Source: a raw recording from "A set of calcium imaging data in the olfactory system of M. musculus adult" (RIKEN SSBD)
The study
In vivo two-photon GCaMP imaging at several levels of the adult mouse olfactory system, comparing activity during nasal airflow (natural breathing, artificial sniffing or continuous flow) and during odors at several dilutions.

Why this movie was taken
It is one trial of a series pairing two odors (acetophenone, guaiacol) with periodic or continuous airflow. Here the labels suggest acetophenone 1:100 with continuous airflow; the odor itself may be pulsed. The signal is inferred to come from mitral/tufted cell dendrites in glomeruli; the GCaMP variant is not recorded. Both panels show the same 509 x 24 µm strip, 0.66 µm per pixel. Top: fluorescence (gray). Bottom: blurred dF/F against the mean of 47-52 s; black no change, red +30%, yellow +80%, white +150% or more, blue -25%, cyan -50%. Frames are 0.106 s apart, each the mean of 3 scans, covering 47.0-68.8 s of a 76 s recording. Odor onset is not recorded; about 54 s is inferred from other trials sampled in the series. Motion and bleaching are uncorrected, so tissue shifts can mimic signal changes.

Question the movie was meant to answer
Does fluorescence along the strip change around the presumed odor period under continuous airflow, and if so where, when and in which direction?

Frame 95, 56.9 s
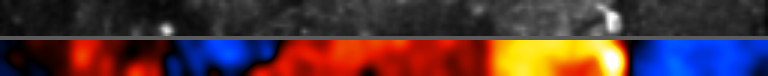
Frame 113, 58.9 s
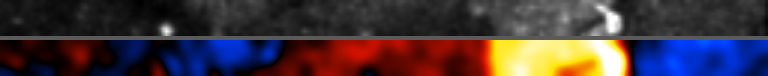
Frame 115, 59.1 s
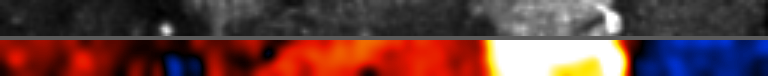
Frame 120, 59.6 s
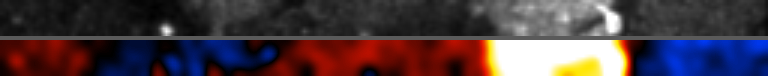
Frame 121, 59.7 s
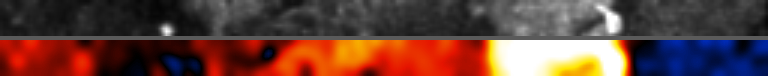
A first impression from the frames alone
Glomerulus-wide suppression with a delayed onset, a step-like release and a lasting overshoot. Seen: the far tuft is only slightly low when its neighbour first exceeds 150%, reaches about -17% by 55.0 s and -20 to -25% from 55.7 s, then returns from about -11% to above baseline in about 0.1 s at 61.2 s and stays 10-20% high. The loss fills the tuft up to its border with no obvious gradient away from the strong neighbour. Inference: that uniformity may favour loss of the tuft's own tonic input or whole-tuft inhibition over inhibition that fades with distance. Focus change remains possible for the later gain.

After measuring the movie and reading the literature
One glomerulus dims while its neighbours respond to odor
In six of six recordings of one strip of mouse olfactory bulb, the same glomerulus dims while its neighbour brightens to an odor; in the two recordings with acetophenone in continuous airflow it then stays about 20% brighter than before until the clip ends, though a focus shift could explain that last part.

What cannot be tested comes first: no reference dye, glutamate signal or drug is available, so the cause of the suppression is untested; and the one focus check that could be run on the overshoot went partly against it.

At rest the far glomerulus is the brightest of four measured, in 6 of 6 movies. When odor arrives its neighbour brightens several-fold and it dims, by 30% on average here against noise of 5%, and by 10-29% in the five other movies. All of its imaged area dims, and moving the measuring box changes little. The repeat trial does the same without measurable shift of the tuft during odor. I take the dimming as neural, about 85%. All six movies show one glomerulus, so no wider group is claimed.

The late start is not established: fitted delay runs from +0.18 s to below zero with the assumed decay, and guaiacol trials show about none. The abrupt release is larger than any baseline step here (29.5 against 11.0 points) but 0 of 1 matching trial shows it, and the middle glomerulus jumps in the same frame.

The lasting overshoot repeats in 2 of 2 acetophenone continuous trials (+24, +21%), is weaker in the periodic one (+13%) and at most +6% with guaiacol. Against it, one small spot loses about 40% of its contrast in just those two trials, and another nearly doubles in one. Focus change remains about 30% likely as its cause.

The first reader's argument from uniformity does not decide the mechanism: 70 um is too short a ruler. The airflow rhythm is split: it collapses during guaiacol (about 11 to 2.8%), as if drive were lost, but an unsuppressed glomerulus also loses part of its rhythm, and with acetophenone the tuft's rhythm grows from 5-8 to 17%.

Could processing have produced this? Averaging three scans blurs the step to about 0.1 s but cannot create it. Unknown black level changes percentages, not direction. Lack of motion correction matters mainly for the overshoot. The clip ends at 68.8 s, so 'lasting' means about 7 s.

Suppressed beside excited mitral/tufted glomeruli are known (PMC11908152), usually with reduced glutamate (PMC8059884), and surviving GABA-B block (PMC8578712); resting activity is uneven and partly airflow-driven (PMC13116878). No source paper was found. This is a repeatable example of a known effect; only the acetophenone after-effect is possibly new.

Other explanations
1. Tissue or focus shift. For the fall, about 5-10%. For the overshoot, about 30%. Evidence for: in both acetophenone continuous trials a small spot (x 365) loses contrast afterwards (0.57 and 0.63 of baseline, against 0.73-0.91 in the other four), and in trial 10 another spot (x 267) gains to 1.82; the main movie shifts by 1-2 px and the dark gap beside the tuft brightens 28% (8% in trial 10); overshoot is graded toward that edge; tuft pattern correlation is 0.88-0.91 afterwards against 0.98-0.99 before odor. Against: displaced ROIs still give +20 to +27%, thirds of the tuft agree (+19 to +26%), and the cell body stays within 4%.
2. Circuit delay of suppression, about 25%. Against: decay kinetics and spill-over suffice in 4 of 6 trials. For: trial 10.
3. Inhibition fading with distance, about 30%. A flat profile over about 70 um does not exclude it; the near edge is also contaminated by a bright cell.
4. Single circuit switch for the step, about 10%. Absent in trial 10; shared with the middle glomerulus at that frame. A brief shared event on ordinary recovery is likelier, though T and M are uncorrelated afterwards (-0.10).
5. Overshoot as rebound, about 15%: it does not decay in 7 s, and L2, barely suppressed or excited, also ends up brighter after acetophenone (+17, +19, +26%).
6. Overshoot as disinhibition by the left glomerulus, which falls to -60 to -63% in 3 of 3 acetophenone and stays at 0 to +5% in 3 of 3 guaiacol trials, about 25%. Against: L2 also gains 14% in guaiacol trial 16, where L does not fall; and in trial 11 L is as low but T gains only 13%.
7. Residual odor drive, arousal or other: the rest.

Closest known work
Nearest: PMC11908152 (passages read): suppressed and excited mitral/tufted glomeruli lie in one two-photon field, and suppression scales with overall excitation. Same: whole-glomerulus suppression beside excitation. Differs: awake mice, concentration series.
PMC8059884 (passages read): suppressive calcium responses nearly always accompany suppressed glutamate; 21% of glomerulus-odor pairs awake, 1.8% anesthetized. Differs: glutamate measured.
PMC8578712 (passages read): suppression in mitral/tufted tufts persisted under a GABA-B blocker and was eliminated by glutamate receptor blockers.
PMC13116878 (passages read): resting activity is uneven between glomeruli, partly airflow-driven, and lets odors cause graded decreases.
PMC7335155 (passages read): inhibitory responses seen in sensory axon terminals.
Economo et al. 2016 was searched for, not found, not opened.
Left as new: only the plateau of raised signal after acetophenone, in 2 of 2 continuous trials, for which I found no match in the passages read and which focus change may explain.

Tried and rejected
Shift search and cell-body centroid: do not explain the fall or the step. ROI displacement and row thirds: fall and overshoot persist. Small-spot contrast as focus monitor: went against the overshoot, so its probability was lowered. Rhythm amplitude with equal detrending in all windows: replaced the earlier sd comparison; one periodic movie supports lost drive and one opposes it. Onset-delay fits: depend on decay constant. Distance profile: flat but not diagnostic. Checks failed partway and were rerun as 16 and 17; a check was cut by the output limit and the missing part rerun in 21.

